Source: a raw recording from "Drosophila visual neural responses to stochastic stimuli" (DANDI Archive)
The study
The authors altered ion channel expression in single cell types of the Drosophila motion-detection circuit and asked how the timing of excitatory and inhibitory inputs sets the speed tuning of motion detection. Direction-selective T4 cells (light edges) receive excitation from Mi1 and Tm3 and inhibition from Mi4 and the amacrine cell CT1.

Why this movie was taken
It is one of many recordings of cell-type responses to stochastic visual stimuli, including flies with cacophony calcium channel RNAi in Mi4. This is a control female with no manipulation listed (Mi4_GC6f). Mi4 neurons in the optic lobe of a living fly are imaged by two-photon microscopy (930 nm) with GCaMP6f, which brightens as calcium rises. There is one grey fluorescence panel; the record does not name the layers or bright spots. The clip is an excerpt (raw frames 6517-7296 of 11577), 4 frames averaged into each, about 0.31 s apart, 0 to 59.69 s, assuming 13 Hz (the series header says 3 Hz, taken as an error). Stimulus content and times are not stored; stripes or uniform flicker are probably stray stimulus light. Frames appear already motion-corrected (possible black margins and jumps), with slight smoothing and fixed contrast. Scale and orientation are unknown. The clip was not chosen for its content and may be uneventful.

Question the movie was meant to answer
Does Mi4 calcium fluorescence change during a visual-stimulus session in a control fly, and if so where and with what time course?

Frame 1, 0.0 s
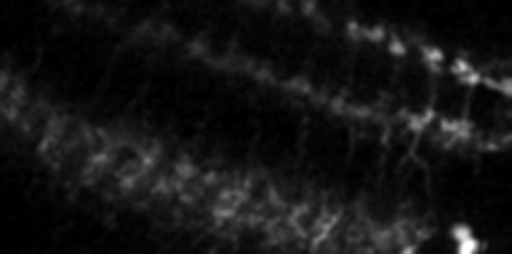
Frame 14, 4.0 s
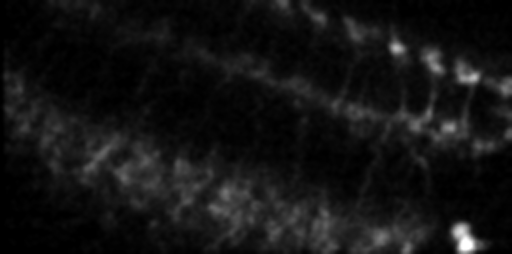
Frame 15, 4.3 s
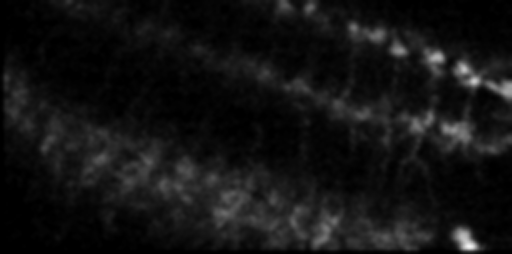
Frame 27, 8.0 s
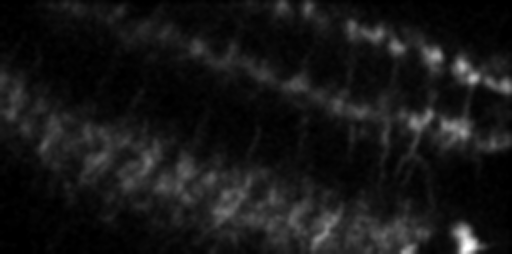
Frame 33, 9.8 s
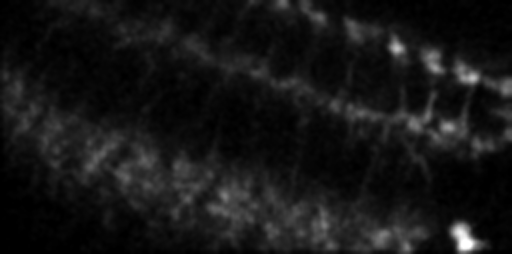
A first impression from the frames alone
Local, roughly ten-second twofold fluorescence swings in the far columns. The far arbors are dim near 3, 15, 23, 34, 45 and 55 s and bright near 9, 19, 27, 40 and 50 s, while near arbors in the same image change by about a tenth or less. They fade and recover within the same outlines, and the abrupt slice changes at 4.0, 9.8 and 23.4 s do not set their level. The fall over several seconds is slower than GCaMP6f decay, so if this is calcium, the drive or the cell sets the pace. The background gives no reason for a slow local rhythm: it could be a repeated stimulus element seen by those columns, a slow network or arousal state, or a slow tilt of that end. Calcium is plausible but not secured, because a slow sideways sway runs with it (next finding).

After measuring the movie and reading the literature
Slow Mi4 swings follow the ten-second stimulus
The slow brightening and dimming of these fly visual neurons keeps step with a repeating ten-second visual stimulus, visible as faint stray-light stripes in the same frames, so it is most likely a local visual response and not a rhythm made by the brain.

The needed controls (stimulus log, calcium-insensitive marker, darkness) do not exist here, so calcium is inferred. The observation itself is secure. Far arbors of the middle band swing about 1.8- to 2.8-fold while the segment nearest the swellings swings 1.14-fold; all 6 dim and 5 bright times are correct. The lower-left end of the lower band swings with them (r = 0.80), so a group of columns is involved.

The movie holds its own clue to the cause. Stray stimulus light makes faint horizontal stripes, strong for about 5 s and weak for about 5 s, in 4 of 6 movies. In this movie the far arbors moved in the predicted direction at 11 of 11 changes of stripe state, dimmer during strong stripes; held-out r = -0.63. Stripes read only from the opposite side of the image give r = -0.61. Two more control flies repeat it (9 of 9 and 11 of 11). In the fourth fly dimming blocks are absent (7 of 11, r near zero), while other blocks brighten with stripes (held-out r = 0.43) amid large motion.

Evidence against must be weighed. Two signals of similar period correlate easily, and in this movie alone 4.8% of surrogate block sequences do as well; the other two flies give 0.3% and 0 of 2000. The derivative relates best to stripes 0.9 s early, and latencies scatter from -0.6 to +2.8 s. The fly moves slightly more in the weak-stripe half.

Tilt or sway remains possible but is less likely. Every bright far-band pixel changes with the same sign, with texture r = 0.92, against 0.58-0.76 at four real slice changes. In-plane motion explains 13% of the variance, and the lock survives its removal (r = -0.67). Slow z drift in step with the stimulus is not excluded.

Averaging four frames cannot create a column-limited 10 s change, although it could alias fast flicker and blurs timing to 0.3 s. Excerpting limits us to six cycles. Registration and fixed contrast do not produce a one-sign local change. Seconds assume 13 Hz.

The slow pace needs no internal clock: stimulus blocks plus settling near 1.5 s describe the trace (r = 0.77). PMC5737883, opened, summarises Mi4 as purely DC-sensitive, so sustained signals are expected. Why only some columns dim is untested. The source paper could not be opened. I conclude that this is probably an ordinary local visual response; the practical gain is that stripes recover missing stimulus timing.

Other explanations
1. Tilt, focus drift or stimulus-locked fly movement, about 0.10. For: no structural marker; slice changes exist; motion differs slightly between states; slow z drift is invisible to in-plane registration. Against: motion regressors explain 13%, 16% and 17% of variance in three flies and leave r = -0.67, -0.67 and -0.59; far pixels all change with one sign.
2. Intrinsic slow network or arousal rhythm that happens to share the period, about 0.05. For: surrogate fraction 0.048 in this movie. Against: 11 of 11 transitions here and the same lock in two other flies.
3. Stray light or detector background, about 0.02. Against: far arbors are brightest when stripes are weak; median background equal in both halves in the three other movies measured; right-side stripe readout gives the same result.
4. Processing (4-frame averaging, excerpting, registration, fixed contrast), bleaching, about 0.01. See full report.

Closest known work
Nearest opened: PMC5737883 (passages). It states, citing earlier imaging, that Mi4, Mi9 and Tm9 are purely DC-sensitive without a discernible high-pass part. Same: sustained Mi4 signals during a stimulus state are expected. Differs: it does not itself image Mi4. Left as new: only that some Mi4 columns sit lower during one half of a 10 s stimulus cycle, in 3 of 4 flies.
PMC8371135 (opened, passages): Tm9 calcium; a few cells decrease to OFF flashes, attributed to receptive fields outside the screen. Same: sign depending on where the cell looks. Differs: Tm9, flashes.
PMC13211874 (opened, passages): noise imaging of C2, C3 and Mi1; names L5 as main Mi4 input. No Mi4 recording in the passages seen.
PMC11450186 and PMC8967382 (listing only, not opened): luminance gain control; related topic.

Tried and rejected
Mean background as a stimulus readout showed no difference between halves. Phase alignment across sessions was not usable. Blocks brightening with stripes failed held-out testing in the main movie (0.05) and rec_15982602 (0.01). I had set aside the brightening blocks of rec_15983307 as motion; the held-out test supports them (0.43), though that movie has large motion. In the RNAi fly, brief stripe bursts coincided with dips in one bright region (r = -0.54 at zero lag), but the stimulus differs and genotype was not tested. Checks ended in script errors; a check redid the analysis.

